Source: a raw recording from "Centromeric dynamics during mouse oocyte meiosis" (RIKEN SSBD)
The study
Confocal time-lapses of mouse oocytes in meiosis, on SUMO, PIAS ligases, Sgo2 and PP2A at centromeres, and on centromeric cohesion.

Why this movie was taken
It is one raw recording of several for the same figure panels, which compare oocytes with a cleavable or a non-cleavable (nc) tether; nobody chose it for what it shows. This oocyte expresses mNeonGreen-PIAS(dn)-Rec8f-CENP-C, dominant-negative PIAS tethered to kinetochores through what is, by its name, a cleavable Rec8 fragment. Left panel: green is mNeonGreen on that fusion, magenta is H2B-mCherry (chromosomes), a maximum projection of 10 planes 2.6 µm apart. Right panel: transmitted light, middle plane only. Each panel is a 30 µm field at 0.119 µm per pixel. There are 145 frames, about 5.58 min apart, from 0 to 803.1 min; 17 are missing and black. The stage at the first frame and any treatment times are not recorded. Jumps of the whole field are probably re-centring. Images are smoothed, gamma 0.8, with one fixed contrast per channel, so a weak channel can show mostly background; bleaching is uncorrected. Depth is lost in the projection.

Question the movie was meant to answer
With this tethered fusion present, how do the chromosomes behave over time, and where and when, if at all, is the green signal seen?

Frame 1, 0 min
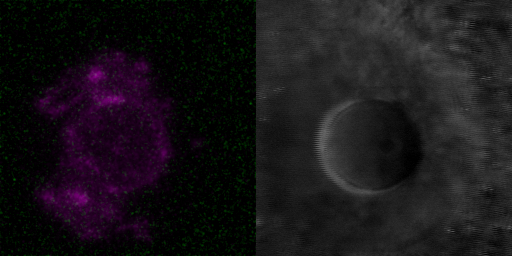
This mouse oocyte is still in prophase I arrest, with its homologous chromosomes held together as bivalents by Rec8 cohesin distal to crossovers. Decondensed H2B-mCherry chromatin forms a rim around a smooth sphere about 12 µm across and spreads into patches beyond it, with a few denser clumps that are probably heterochromatin. The sphere is best read as the large nucleolus of a germinal vesicle, matching a surrounded-nucleolus or similar configuration. The nuclear envelope is not clear, but nothing suggests that it has broken down.

On resumption, an oocyte normally dissolves this nucleus, condenses its bivalents and aligns them on a spindle. At anaphase I, separase cuts Rec8 along the arms, while Sgo2-PP2A keeps centromeric Rec8 uncut so sister chromatids stay paired until meiosis II.

The experiment asks whether SUMO ligation by PIAS at centromeres matters for this behaviour. CENP-C should bring dominant-negative PIAS to kinetochores, and the Rec8 fragment should presumably let separase release it at anaphase I, unlike the nc version.

No kinetochore signal is detectable yet: mNeonGreen gives only scattered speckle, as dense outside the chromatin as within, so the fusion may be too scarce, too diffuse or not yet made.

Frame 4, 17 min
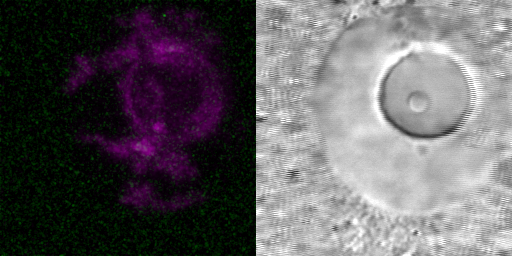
The oocyte is still in prophase arrest, or only just resuming meiosis: its germinal vesicle is intact, with a smooth nuclear envelope roughly 24 µm across separating clear nucleoplasm from granular cytoplasm. The first note could not make out this envelope, and better focus now shows it. The sphere inside is confirmed as the nucleolus, with a small rounded inclusion, probably a nucleolar cavity.

Within the nucleus, the chromatin is rearranging. H2B-mCherry still rims the nucleolus, but by 17 min the patches beyond it are more drawn out and separated by clearer gaps, some reaching the nuclear periphery. This could be early condensation, but nuclear rotation or a shifted focal range would also change the projected pattern, and no individual bivalents are resolved. The nucleolus also sits slightly more off-centre, perhaps stirred by cytoplasmic actin forces known to move oocyte nuclei.

mNeonGreen still shows only scattered speckle, with no centromeric foci, so recruitment of the fusion by CENP-C remains undetected.

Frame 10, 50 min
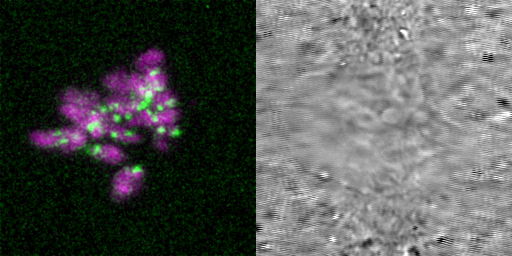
The oocyte has resumed meiosis and undergone germinal vesicle breakdown, presumably driven by rising CDK1 activity. Its nucleolus disassembles first and fast, shrinking from about 11 to 7 µm by 22 min and 3 µm by 28 min, with its H2B rim contracting too. The nuclear boundary is indistinct by 28 min and unrecognisable by 33 min, and a patch of clear, granule-poor cytoplasm remains. Chromatin strands draw together and, by 50 min, have condensed into compact bodies, probably bivalents, as in early prometaphase I.

The fusion now reaches kinetochores: faint mNeonGreen foci appear at 28 min, clear ones at 33 and bright ones at 50. Several sit at chromosome ends, as expected for telocentric mouse chromosomes. Envelope breakdown may have admitted cytoplasmic fusion; continuing translation or cell-cycle control of CENP-C binding could also contribute. Many foci lie towards the cluster's interior, perhaps because kinetochores are gathering around early spindle microtubules, which are unlabelled.

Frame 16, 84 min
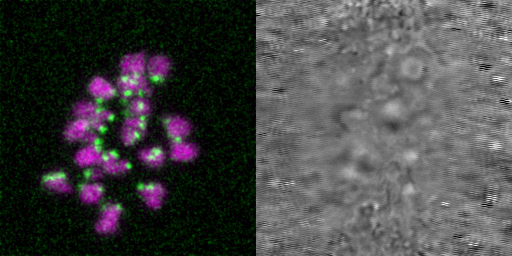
The oocyte is in early prometaphase I, and its crowded chromosomes have separated into compact, probably bivalent bodies. Gaps open among them by 61-67 min, and by 84 min I can count roughly 18, close to the 20 bivalents expected, spread over about 21 µm along the cluster's long axis compared with 18 µm at 50 min. Continuing condensation and outward pushing by growing microtubules could both contribute. In other mouse oocytes, chromosomes move onto the surface of a microtubule ball before forming a belt.

The fusion stays bright at kinetochores. On many outer chromosomes the foci face inward with arms outward, strengthening the earlier idea of gathering around a central, unlabelled microtubule mass. The lowermost chromosome shows one clear focus at 50 min and two from 61 min, both at its inward end; these could be sister or homologous kinetochores. There is no metaphase plate and no consistent stretching between opposed kinetochores, so stable biorientation is not evident. Tethered PIAS(dn) has not blocked individualisation.

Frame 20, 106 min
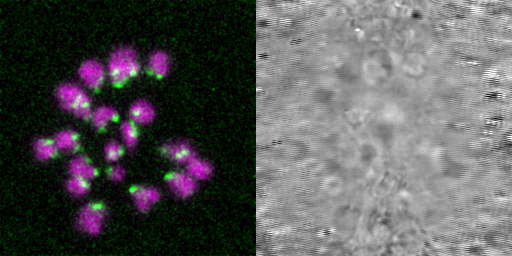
Bivalents are still moving outward, away from one another, onto what looks like the surface of a rounded mass, probably the unlabelled microtubule ball of prometaphase I. The crowded left-hand group loosens mainly after 89 min, and by 106 min the cluster has widened from about 18 to 21 µm, with most chromosomes bordering an open interior.

The inward orientation of kinetochores is now clearer: around much of the rim, the fusion's foci face the interior while the arms point outward. Chromosomes projected in the middle often carry foci over their bodies, as expected if a shell is seen partly from above or below. A small body appearing there at 95 min and gaining a focus by 106 probably entered the imaged depth. This favours a shell over a flat ring or finished belt.

Some bivalents show two foci on the same inward face, so stable biorientation is still not evident. Tethered PIAS(dn) remains bright at kinetochores without preventing this outward arrangement.

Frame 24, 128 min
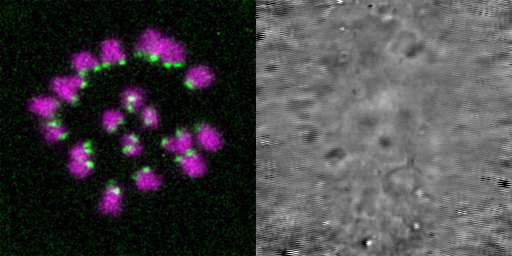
The oocyte's bivalents have moved further onto the surface of the presumed microtubule ball, and their kinetochores now trace its outline. By 117 min the fusion's foci along the upper rim form a smooth arc with chromosome arms outside it, and by 128 min that order extends down the left side. This alignment suggests kinetochores held against a common curved surface, probably by lateral microtubule contacts, with arms pushed outward. The lower-right group remains less orderly.

Several rim bivalents carry two foci side by side on the inner face, about 2 µm apart, probably homologous kinetochores lying along the surface. One central bivalent shows foci towards opposite ends at 128 min, but a single projected view does not establish biorientation.

Four bivalents still project inside the ring, so a shell, or a forming belt with stragglers above or below, fits better than a finished belt. The small central body of 106 min is no longer distinct by 117; it may have left the imaged depth or overlapped a neighbour. The fusion stays bright at kinetochores, and tethered PIAS(dn) has not prevented this arrangement.

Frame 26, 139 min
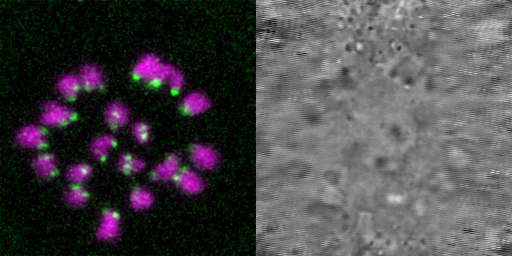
The oocyte remains in prometaphase I, with its bivalents still spread over the presumed microtubule ball. I count about 19-20, close to the full set of 20. Four still project inside the ring, so belt formation is incomplete, and the cluster's slight widening from about 23 to 24 µm is too small to build on.

Local attachments are still shifting. The touching pair at the lower left separates, with their centres about 1.8 µm apart at 128 min and 2.8 µm at 139, changing which way their kinetochores face. The leftmost central bivalent takes on a crescent shape as its two foci move from about 1.5 to 2.2 µm apart. Its homologous kinetochores may be coming under opposing pull, but turning into the image plane could look the same. The lowest central bivalent now has its foci aligned along one side, with chromatin projecting opposite, which argues against stable biorientation there.

The fusion stays at kinetochores, with no consistent loss, as expected before separase activation.

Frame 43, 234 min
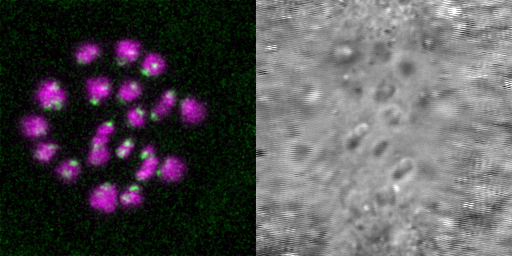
The oocyte is still in prometaphase I about 3.4 h after germinal vesicle breakdown, but its bivalents are leaving the orderly kinetochore-in arrangement. Through 156 min most rim kinetochores still face the interior. By 218 min the rim is uneven and more bivalents project inside it, and by 234 min about seven do. The cluster narrows from about 24 to 22 µm, with no metaphase plate.

Inner bivalents are sharp in the transmitted-light mid-plane while many rim ones look blurred, so they probably lie at different depths, supporting a curved shell over a flat ring.

At 234 min, several inner bodies are elongated along similar axes. One on the right carries fusion foci at opposite ends about 3.3 µm apart, a good candidate for homologous kinetochores under opposing tension. This might reflect the ball becoming bipolar, though the longest body could be two overlapping bivalents.

The fusion foci are dimmer but remain at kinetochores. Bleaching or depth could explain this; without anaphase, it is not evidence of separase cleavage.

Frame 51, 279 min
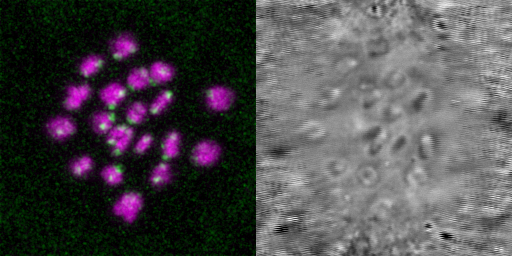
The oocyte, about 4 h after germinal vesicle breakdown, is still in prometaphase I, with its bivalents gathering inward unevenly. No plate forms and the cluster's width holds near 22 µm. One left-side bivalent, distinct from its rim neighbours by 257 min, joins the inner group by 279 with its fusion foci facing the interior, consistent with kinetochore-led movement. Two on the right do the reverse: the upper one's distance from its nearest elongated neighbour grows from about 3.4 to 7 µm, mostly after 262 min. Perhaps these lag outside a spindle that is becoming bipolar; spindle rotation could contribute.

The longest body was indeed two bivalents: it narrows at the middle by 240 and its parts then shift. Several inner bivalents now share a tilt, some with foci at opposite ends, as if homologous kinetochores face opposite poles. The upper-right candidate shortens at 273 and lengthens again, so tension may fluctuate, or it may be tilting.

The fusion stays at kinetochores, with no anaphase.

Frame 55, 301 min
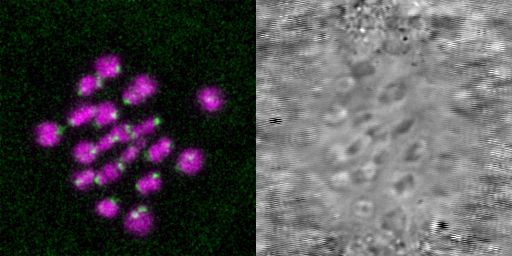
The oocyte's spindle, unlabelled here, has very probably become bipolar, and inner bivalents are stretching along one common axis. By 290 min, two lie end to end with fusion foci at their tips. By 301 at least five elongated inner bivalents run nearly parallel, and the clearest have foci at opposite ends about 3.2-3.3 µm apart. The upper candidate's span rises from about 2.6 µm at 279 min, consistent with homologous kinetochores pulled poleward against intact arm cohesion, although tilt could add to the change. Parallel bodies in the transmitted-light mid-plane support a shared orientation.

Alignment lags behind this: bivalents remain strung along the axis instead of forming a plate across it, and the end-to-end pair shifts apart again, so the oocyte is in late prometaphase I. Rounder outer bivalents show less stretch. The isolated one on the upper right remains roughly 8 µm from its neighbours, perhaps near a pole.

The fusion persists at kinetochores, so tethered PIAS(dn) has not prevented apparent biorientation of several bivalents.

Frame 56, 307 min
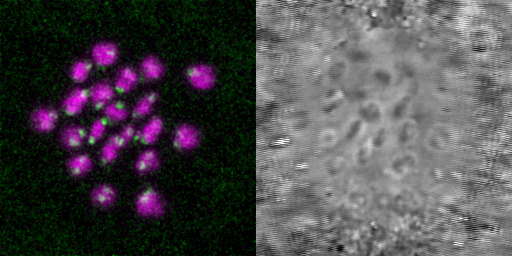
The oocyte's presumed spindle is turning, and its bivalents are reshuffling within it. Outer bivalents rotate together by roughly 5°, while the long axes of several inner ones swing about 15-20° the same way, suggesting local rearrangement on top of spindle rotation. The inner chain breaks up: its lower member slides away from the middle one, with fusion foci at both ends about 2.7 µm apart, as expected for homologous kinetochores under opposing pull. The middle one now looks rounder, having lost tension or tilted.

The long upper-right body at 301 min was two overlapping bivalents, not one stretched bivalent; they now lie about 3.4 µm apart, bringing the count to the full 20. This separation narrows the gap to the isolated bivalent to about 6 µm; that one now shows fusion signal facing the others.

More inner bivalents lie side by side, but in staggered ranks without a plate, so this remains late prometaphase I. The fusion persists at kinetochores.

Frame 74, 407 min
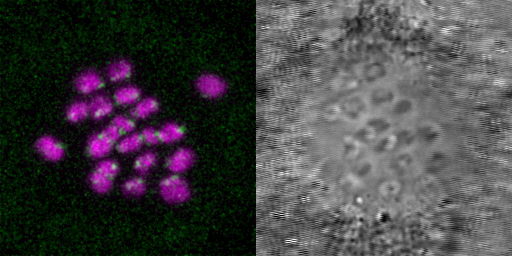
The oocyte's bivalents are beginning to gather across the presumed spindle, but congression is incomplete about 6.2 h after germinal vesicle breakdown. It does not proceed steadily. Setting aside two outliers, the group spans about 16 µm along the shared axis at 307 min, stretches to about 21 µm at 340 when many inner bivalents form end-to-end chains with fusion foci at several tips, and narrows to about 13 µm by 407, leaving a broad, staggered band roughly across that axis. The chains break up by 357 and partly re-form later, so attachments and tension probably keep changing.

The inner axes turn by about 30° while the line joining the outliers barely turns, so whole-spindle rotation, as I suggested earlier, cannot explain all of this. The two outliers now lie about 20 µm apart near opposite ends of the axis, perhaps at the poles, and the right one is again about 7 µm from its nearest neighbour.

Fusion foci are dimmer but remain on many bivalents; without anaphase, bleaching, tilt or depth could explain this. Blaming PIAS(dn) for poor alignment would require a control.

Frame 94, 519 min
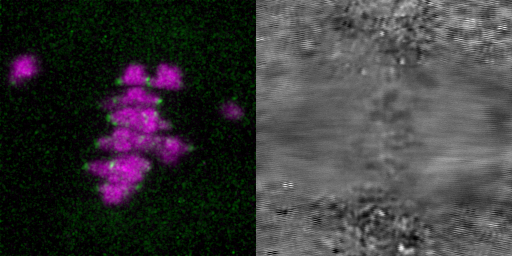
The oocyte has assembled most of its bivalents into a metaphase I plate, about 8 h after germinal vesicle breakdown, with two bodies still off it. At 424-446 min the chromosomes look round and evenly spaced, probably because the spindle has tilted to be viewed almost end-on. I now count 21 bodies, including the right outlier that leaves the imaged depth near 429. That is one more than the 20 bivalents, so one pair may have come apart into univalents.

By 480 the axis lies in the image plane, with faint fibrous texture along it. Later narrowing is real congression: the group shrinks from about 15 to 11.5 µm by 502. The left outlier of 407 min is probably among the laggards that join. Foci line both poleward faces, as expected for bioriented homologous kinetochores pulling against arm cohesion.

A large body emerges on the left at 463-474, perhaps the former right outlier after the spindle swung through the line of sight. The right one is different: it leaves the group's edge at 435-446 with a fusion focus, and its H2B signal stays near a third of the large outlier's for over an hour. It is therefore probably truly small, a univalent or the smallest bivalent. Tethered PIAS(dn) has not prevented plate formation.

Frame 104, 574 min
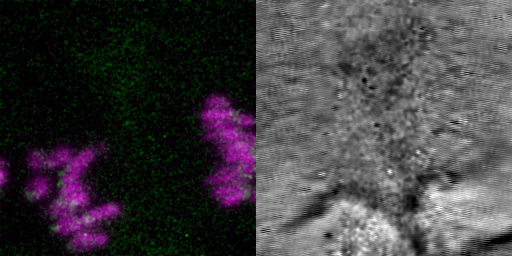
The oocyte has entered anaphase I, about 9 h after germinal vesicle breakdown. The plate is whole at 563 min; by 569 the homologous chromosomes have parted into two sets with centres about 8 µm apart, still joined in places, and by 574 they are about 20 µm apart. Arms of the left set trail toward the midzone, as expected when kinetochores lead. Separase has presumably cut Rec8 along the arms. Granular cytoplasm now fills the space between the sets, and the dark folds below may be an ingressing cleavage furrow.

The fusion is still on poleward kinetochores at 569, clearest on the right set, so separation begins before any large loss. By 574 the foci have dimmed by about a quarter from 563 but remain over the chromatin. This need not be separase cutting the Rec8f linker: kinetochore foci also dim at anaphase in two oocytes of this set with the non-cleavable tether, so motion and depth are enough.

The small right body closes from about 5 to 3.5 µm from the plate between 519 and 530, then is gone by 535; it may have joined unseen. The large left outlier is still off the plate at 558, and a body lies beyond the left set at 574, so anaphase probably began with an unaligned bivalent. Whether sisters remain paired is not resolved.

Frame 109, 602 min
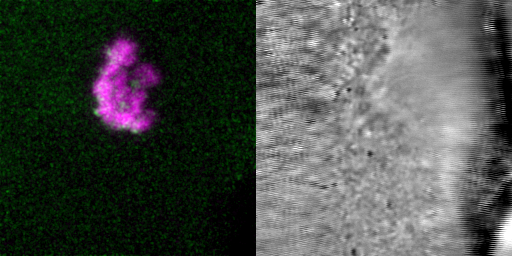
The oocyte completes most of anaphase I movement and enters telophase I, when its chromosomes clump. The gap between the sets' facing edges, about 9.5 µm at 574, reaches 14 µm at 580 and 19 µm at 586, then only about 20 by 591, so spindle elongation is probably slowing. Arms trail toward the midzone.

Two granule-free zones, presumably spindle halves, now flank a thin line across the midzone from 580 min. This could be compacting microtubule overlaps or the two membranes of a closing furrow; cytokinesis itself is not resolved.

By 602, after a field jump, one set has compacted into a crescent about 12 µm long. Its convex side carries faint fusion foci, with chromatin projecting opposite, so it is probably the left set, and the dark edge beyond the clear zone may be a new cell boundary.

The foci are dimmest at 586-591, at roughly 60% of their metaphase contrast, but never vanish. Some fusion therefore stays on kinetochores through anaphase. In one sibling oocyte with the cleavable tether the foci also stay bright throughout, so this tether is evidently not emptied by separase; centromeric Sgo2-PP2A could perhaps shield it. Both channels look brighter at 602, so depth prevents claiming recovery.

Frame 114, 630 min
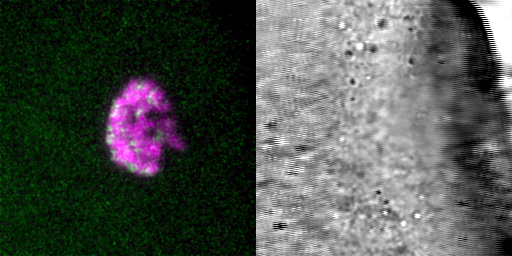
The oocyte is in late telophase I, with the retained chromosome set staying condensed and regrouping, as expected when meiosis II follows without an interphase. Its kinetochores carry distinct fusion foci along the convex, poleward side from 608 min. One chromosome lags: its bright focus faces the mass while its arm trails toward the midzone, until it becomes less distinct against the mass at 630. By then the crescent, still about 12 µm long, has become an oval with foci scattered over it, probably because the set is turning toward face-on while its chromosomes gather.

The clear spindle zone between the set and the cell edge narrows as granular cytoplasm encroaches, suggesting midzone microtubules are disassembling or leaving the plane. The second set is not in view, so polar body extrusion remains unconfirmed.

Focus contrast climbs back to its metaphase level by 613-630, so kinetochores hold intact fusion after anaphase. Separase is active only briefly and then inhibited again (PMC12436617), so newly made fusion could rebind. But H2B-mCherry brightens too as the set compacts, and foci in a sibling oocyte with the non-cleavable tether recover similarly, so compaction and focus explain it without cleavage and reloading. Sister pairing remains unresolved.

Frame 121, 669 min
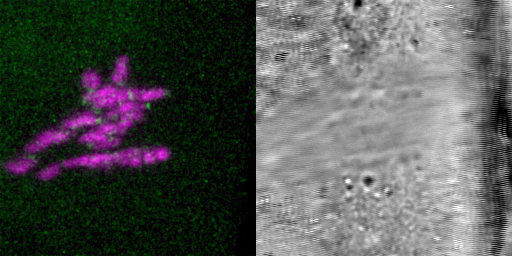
The oocyte has gone straight into meiosis II: the retained chromosomes leave their telophase clump and come under the control of a new, probably bipolar spindle. The set stays compact until 647 min, when gaps open on its concave side and bright fusion foci lie there as well as along the convex side, suggesting kinetochores are being reoriented. Dispersal is then fast: by 658 min bodies are individually visible, and by 669 they spread over about 20 µm, up from roughly 12 µm at 630. Many are drawn out in parallel rows along a granule-poor, fibrous zone, presumably the spindle.

No plate has formed, as in prometaphase II. The lower row, over 12 µm long, is probably several chromosomes end to end. Spreading along the axis could be normal early congression or single chromatids lacking partners; overlap hides sister pairing, so failed cohesion cannot be inferred.

Fusion foci persist on many chromosomes. They dim by about a third between 647 and 669 min but do not become fewer; loss of overlap as the clump opens, depth, bleaching or some release could each contribute.

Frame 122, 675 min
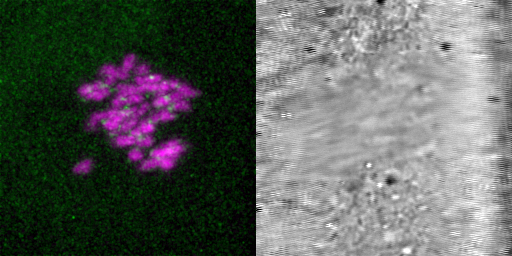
The oocyte's meiosis II chromosomes are drawing back together along the spindle, so the wide spread at 669 min was transient. In under 6 min the group shortens from about 20 to 15 µm, mainly because left-hand chromosomes move inward. The 12 µm lower row gives way to a clump about 6 µm long and a small separate body, supporting several chromosomes end to end. Fibrous texture still runs along the same axis, so spindle tilt alone probably does not explain the shortening; kinetochore-driven congression is likelier.

Congression is incomplete: short, mostly co-tilted bodies form a broad mass rather than a narrow plate, and one small chromosome body lies about 6 µm from its nearest neighbour. It may be a lagging chromosome or an unpaired chromatid.

Fusion foci within the mass brighten a little while their number hardly changes, so their dimness at 669 min was at least partly due to depth or spreading rather than lasting loss. They do not resolve into pairs at opposite poleward faces, leaving sister cohesion and biorientation undetermined.

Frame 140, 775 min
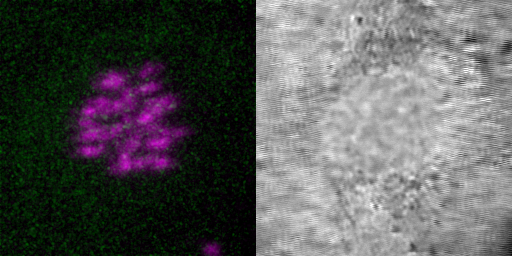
The oocyte's meiosis II chromosomes stay in a broad group for another 100 min without a recognisable plate. By 692 min the mass opens into rounder bodies separated by gaps. By 742 min many are elongated and nearly parallel, and the group reaches about 16 µm across before returning to about 14 µm. The granule-poor spindle zone is rounded now, so the spindle may be tilted toward the viewer, and poor alignment cannot be separated from a face-on plate.

The small body of 675 min is no longer separate at 680. A different body appears at 686 on the cortical side, and at 692-703 a second, brighter one enters beside it, beyond the visible cell margin where cytoplasmic fusion signal falls away. They keep about 5 µm apart and swing round the spindle together. The outer one still carries fusion. These are probably first-polar-body chromosomes, which would be indirect evidence that the polar body was extruded; the inner one could instead be stranded near the cortex. Neither is good evidence for scattered chromatids. A dim upper body separates by 753 min and lies nearer by 775.

Overlap still prevents the count that would test sister pairing. Fusion foci fade after 692 min. H2B-mCherry dims and blurs too, so release from kinetochores is not established.

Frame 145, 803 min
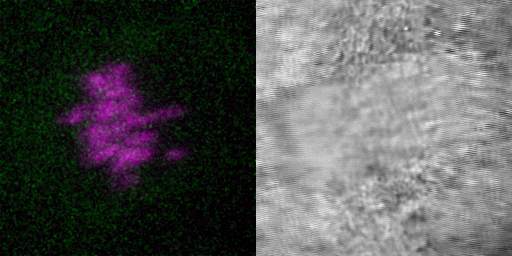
The oocyte's meiosis II chromosomes now lie in a broad, plate-like band across the spindle, with no anaphase II by the final frame. From 786 to 803 min the main mass narrows along the spindle axis from about 13 to 9 µm and stays about 14 µm across it. The rounded, granule-poor zone meanwhile becomes elongated and fibrous, so the spindle is probably rotating into the image plane, and the rounder arrangement at 775 min was in part a tilted view. Some congression may have contributed to the narrowing.

Alignment remains incomplete: thin chromatin projects from both sides, and one body on the right, continuous with the mass at 798, is separate by 803. These may be unaligned chromosomes or single chromatids, but sister pairing is unresolved. The distant body, probably polar-body or cortical chromatin, fades out by 792, probably leaving the imaged volume.

No persistent fusion foci stand out, although the chromatin is also dim and blurred, so loss from kinetochores remains unproven.

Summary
A mouse oocyte arrested in prophase I holds homologous chromosomes together as bivalents through arm cohesin, then divides twice without an interphase. Here the nucleolus and germinal vesicle break down between about 17 and 33 min, and the chromatin condenses into about 20 bivalents. By 106-128 min they coat a presumed microtubule ball, kinetochores facing inward and arms outward. From about 234-307 min inner bivalents stretch along a shared axis, implying that the unlabelled spindle becomes bipolar. Alignment is slow: a metaphase I plate forms only by about 502-519 min, with two bodies still off it. Homologues are parting by 569 min, presumably because separase cuts arm Rec8, and are 20 µm apart by 574. The retained set clumps through about 640 min, disperses from 647 and enters meiosis II directly. Its chromosomes spread, regroup and form a broad, incompletely aligned band by 803 min, with no anaphase II. Polar body extrusion is not seen directly, but chromatin beyond the cell margin at 692-703 min suggests it happened.

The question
Partly. The fusion is undetectable on chromatin at 0-17 min, appears as faint kinetochore foci at 28 min as the nucleus breaks down, is bright by 50, and persists, dimming, through metaphase I. It is still on poleward kinetochores as homologues part at 569, dims to roughly 60% of metaphase contrast by 586-591, regains it by 613-630, and fades after 692 as chromatin also dims. Oocytes with the non-cleavable tether also show an anaphase dip, and one sibling with the cleavable tether stays bright, so this movie does not demonstrate Rec8f cleavage. Despite the tethered PIAS(dn), bivalents individualise, apparently biorient, largely align and separate. Anaphase came about 9 h after nuclear breakdown, against roughly 5.5-7 h in four other oocytes (two of each tether), so the delay cannot be pinned on the construct. Whether centromeric cohesion weakens is unresolved, because sister pairing is not visible.

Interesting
1. Anaphase I probably began with an unaligned bivalent: a large body stayed near one pole through 558 min and one lay beyond that set at 574. Meiosis I is known to tolerate rare misaligned bivalents (PMC3898714). Moderately sure; it left the field briefly. Image Mad2 and securin with full-depth chromosome tracking, with and without the fusion.

2. At 424-429 min I count 21 bodies, and one persistently small body then sits apart on the spindle until 530. One bivalent may have come apart into univalents, or the small body may be the smallest bivalent. Low to moderate confidence; counts rest on a projection. Count bivalents in metaphase I spreads against untethered controls.

3. The fusion remains on kinetochores through anaphase I despite its cleavable name. The tether may escape separase, perhaps shielded by Sgo2-PP2A, or be replaced by new fusion. Moderately sure that it remains; unsure why. Photoconvert the fusion before anaphase, add a separase sensor, and compare nc in full three-dimensional stacks.

